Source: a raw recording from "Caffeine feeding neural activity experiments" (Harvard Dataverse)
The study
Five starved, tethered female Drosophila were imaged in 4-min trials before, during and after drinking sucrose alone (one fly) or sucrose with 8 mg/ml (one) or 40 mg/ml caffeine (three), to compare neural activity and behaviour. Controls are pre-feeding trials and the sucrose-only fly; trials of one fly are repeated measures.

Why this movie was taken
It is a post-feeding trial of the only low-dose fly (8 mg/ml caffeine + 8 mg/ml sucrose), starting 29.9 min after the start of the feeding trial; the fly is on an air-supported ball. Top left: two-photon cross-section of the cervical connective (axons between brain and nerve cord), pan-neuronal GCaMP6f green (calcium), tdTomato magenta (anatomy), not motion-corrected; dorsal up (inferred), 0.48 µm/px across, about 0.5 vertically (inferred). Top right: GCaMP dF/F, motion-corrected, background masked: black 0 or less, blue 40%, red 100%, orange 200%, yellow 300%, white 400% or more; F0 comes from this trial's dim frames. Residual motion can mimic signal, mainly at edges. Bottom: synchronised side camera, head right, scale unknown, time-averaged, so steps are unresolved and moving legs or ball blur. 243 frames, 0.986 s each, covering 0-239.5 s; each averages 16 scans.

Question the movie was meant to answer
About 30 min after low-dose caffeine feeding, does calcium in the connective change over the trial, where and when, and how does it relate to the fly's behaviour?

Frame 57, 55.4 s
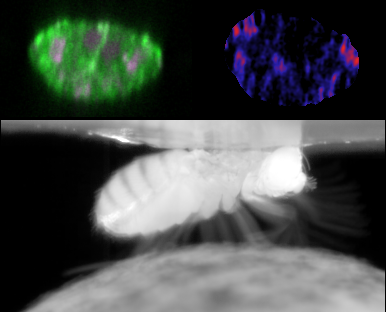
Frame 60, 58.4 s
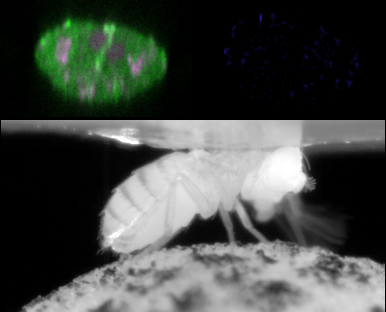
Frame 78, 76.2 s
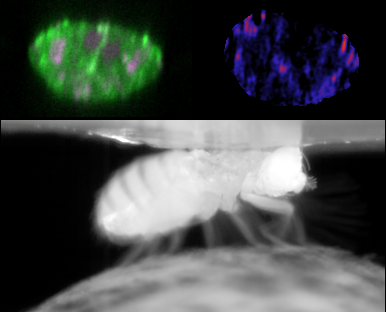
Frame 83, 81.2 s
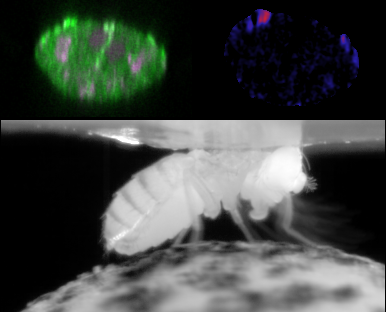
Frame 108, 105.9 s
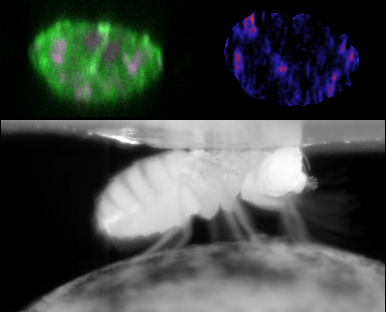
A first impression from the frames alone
A small central axon group has its own schedule, often leading the broad rise and once staying on for about eight seconds. Seen: this focus nears or passes 100% dF/F in many bouts (61.4, 76.2, 113.8, 239.5 s). It can stand almost alone (163.3, 211.8 s), often precedes the broad rise by a second or more (97.0, 145.5, 234.6 s), and is missing from other vigorous frames (64.3, 122.7 s). It stays strong from 163.3 to 171.2 s while the section averages only 7-14%. It often coincides with a folded or reaching foreleg and a raised or moving abdomen, but each has exceptions. According to the notes, raw GCaMP there rises about 76% against 8% for tdTomato. Inference: a command or feedback for one limb or postural component, separate from the general movement signal. The focus lies at the ventral end of a GCaMP-bright oblique midline stripe, so a small sideways shift of that stripe must be excluded.

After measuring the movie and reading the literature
Midline nerve-fibre spot lights as walking starts
In one four-minute trial of one caffeine-fed fly, a spot a few micrometres wide in the nerve bundle linking brain and body lit up at 24 of 25 walking starts, but during walking it varied with leg and body pose and with sideways shift of the bundle, so what it signals is not known.

What is missing comes first. Command versus feedback, steering and cell identity need unaveraged scans, ball velocities, joint tracking and identified lines; none was available. Everything below concerns one trial of one fly.

A patch of axons beside the midline, about 6 x 4 um on the ventral part of a bright oblique stripe, brightens repeatedly to 70-105% dF/F while the rest of the section averages 5-18%. The first reader's named frames hold, and it is present before frame 46.

Could the display or averaging make it? It is in the raw green channel after my own registration, so the dF/F map did not create it: GCaMP +87%, tdTomato +11%. Sliding the quiet image yields at most +17%. Groups with similar displacement differ strongly, 110 against 181 and 109 against 174 units, though matching is imperfect and two groups hold only 10 and 11 frames. Averaging sixteen scans hides motion within each second, and an out-of-plane contribution remains possible, because displacement correlates 0.72 with the spot.

The spot accompanies 24 of 25 walking onsets, against 46% of arbitrary windows. It does not rise before the onset frame, and the rest of the connective rises too. Its apparent lead (asymmetry 0.38, interval 0.25-0.52) mainly reflects a shorter signal: the spot rises and falls with ball motion, while the rest lingers. A half-rise comparison did not support a consistent lead.

Walking alone does not determine it. It stays lit in all nine frames at 163-171 s and dark in all eight at 175-182 s, although the ball moves vigorously in the latter. Within walking, ball blur and the rest of the connective predict nothing, whereas leg and abdomen pictures explain 62% in held-out blocks. Foreleg folding contributes (partial r=0.48), but displacement alone predicts as well as the legs, and other limb relations disappear once it is included. One limb or posture cannot be singled out. Turning is a suspicion that my crude streak measure did not support.

None of four other movies shows an equally isolated spot; the sucrose fly has a weak candidate on its stripe and another patch that behaves oppositely. Nothing ties it to caffeine.

The text read in the source paper reports walking-related fluctuations, not this spot. The nearest opened work already shows single connective axons varying within walking, mainly with turning, and ascending axons reporting walking onset and foreleg movement. What remains is one unassigned example of a known kind.

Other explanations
1. In-plane sliding of the bright stripe, about 2%. Against: at most +17% when simulated; upper stripe flat; matched groups still differ by 59-65%.

2. Out-of-plane motion bringing a GCaMP-bright, tdTomato-poor object into the section, about 8%, and possibly part of the amplitude. For: r=0.72 with displacement, 0.70 with tdTomato, displacement as good a predictor as legs. Against: on and off at similar displacement, fixed place, and focus relates more to displacement one frame later than one frame earlier (0.48 v 0.26). Bleed-through may explain the red rise (slope 0.07) but was not separated from motion.

3. The general walking signal with faster calcium clearance, about 22%. For: starts with the rest, no pre-onset rise, and is symmetrical about ball motion (0.32, 0.33) whereas the rest lags (0.19, 0.54). Against: lit and dark stretches within walking, and no within-walking prediction by rest or ball blur.

4. Suppression during proboscis extension, about 5%. Dark in the long extended stretch, but the crude measure gives r=-0.10 within walking and its region is shared with the foreleg; one chosen example at 116.8 s was 79%.

5. Caffeine effect, about 3%. Not testable: one low-dose fly, no pre-feeding trial opened; a weak similar candidate occurs after sucrose.

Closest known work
Nearest: PMC9605690 (Aymanns et al. 2022; passages opened). Same connective section; many descending axons encode walking and, within walking, activity varies mainly with turning, weakly with speed. Differs: descending neurons only, measured ball and 3D pose; this spot is not described in the passages read. Its medial axons near the giant fibres encode resting, opposite in sign. Left as new: only the place and timing of one unassigned bundle in one fly.

PMC10076225 (Chen et al. 2023; passages opened): ascending neurons encode walking epochs and onset, turning, foreleg movement, proboscis extension. Differs: sparse lines; no positional match attempted.

PMC6197219 (Chen et al. 2018; passages opened): pan-neuronal connective imaging, DNa01 turning signals, MDN activity before backward walking. Differs: identified cells.

PMC10168698 (Aimon et al. 2023; passages opened): some brain regions activate before spontaneous walking, most at or after onset. Differs: brain, higher time resolution.

PMC12279373 (abstract only): sustained and transient steering cells. Lead only.

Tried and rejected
Ball-streak curvature and offset as turn and side-slip measures: r 0.12-0.13, partial up to 0.24, unvalidated. Proboscis brightness: r=-0.10 in walking. Half-rise onset comparison: scattered, with the rest earlier in 18 of 31 events, same frame in 7 and later in 6; this goes against a general lead, although earlier bouts fell in the search window. First registration script failed and was replaced. Rigid and optic-flow registration agree (+85 and +87%). Search for the same spot elsewhere: weak candidates only, one opposite. Midline octopaminergic axons: no match found.

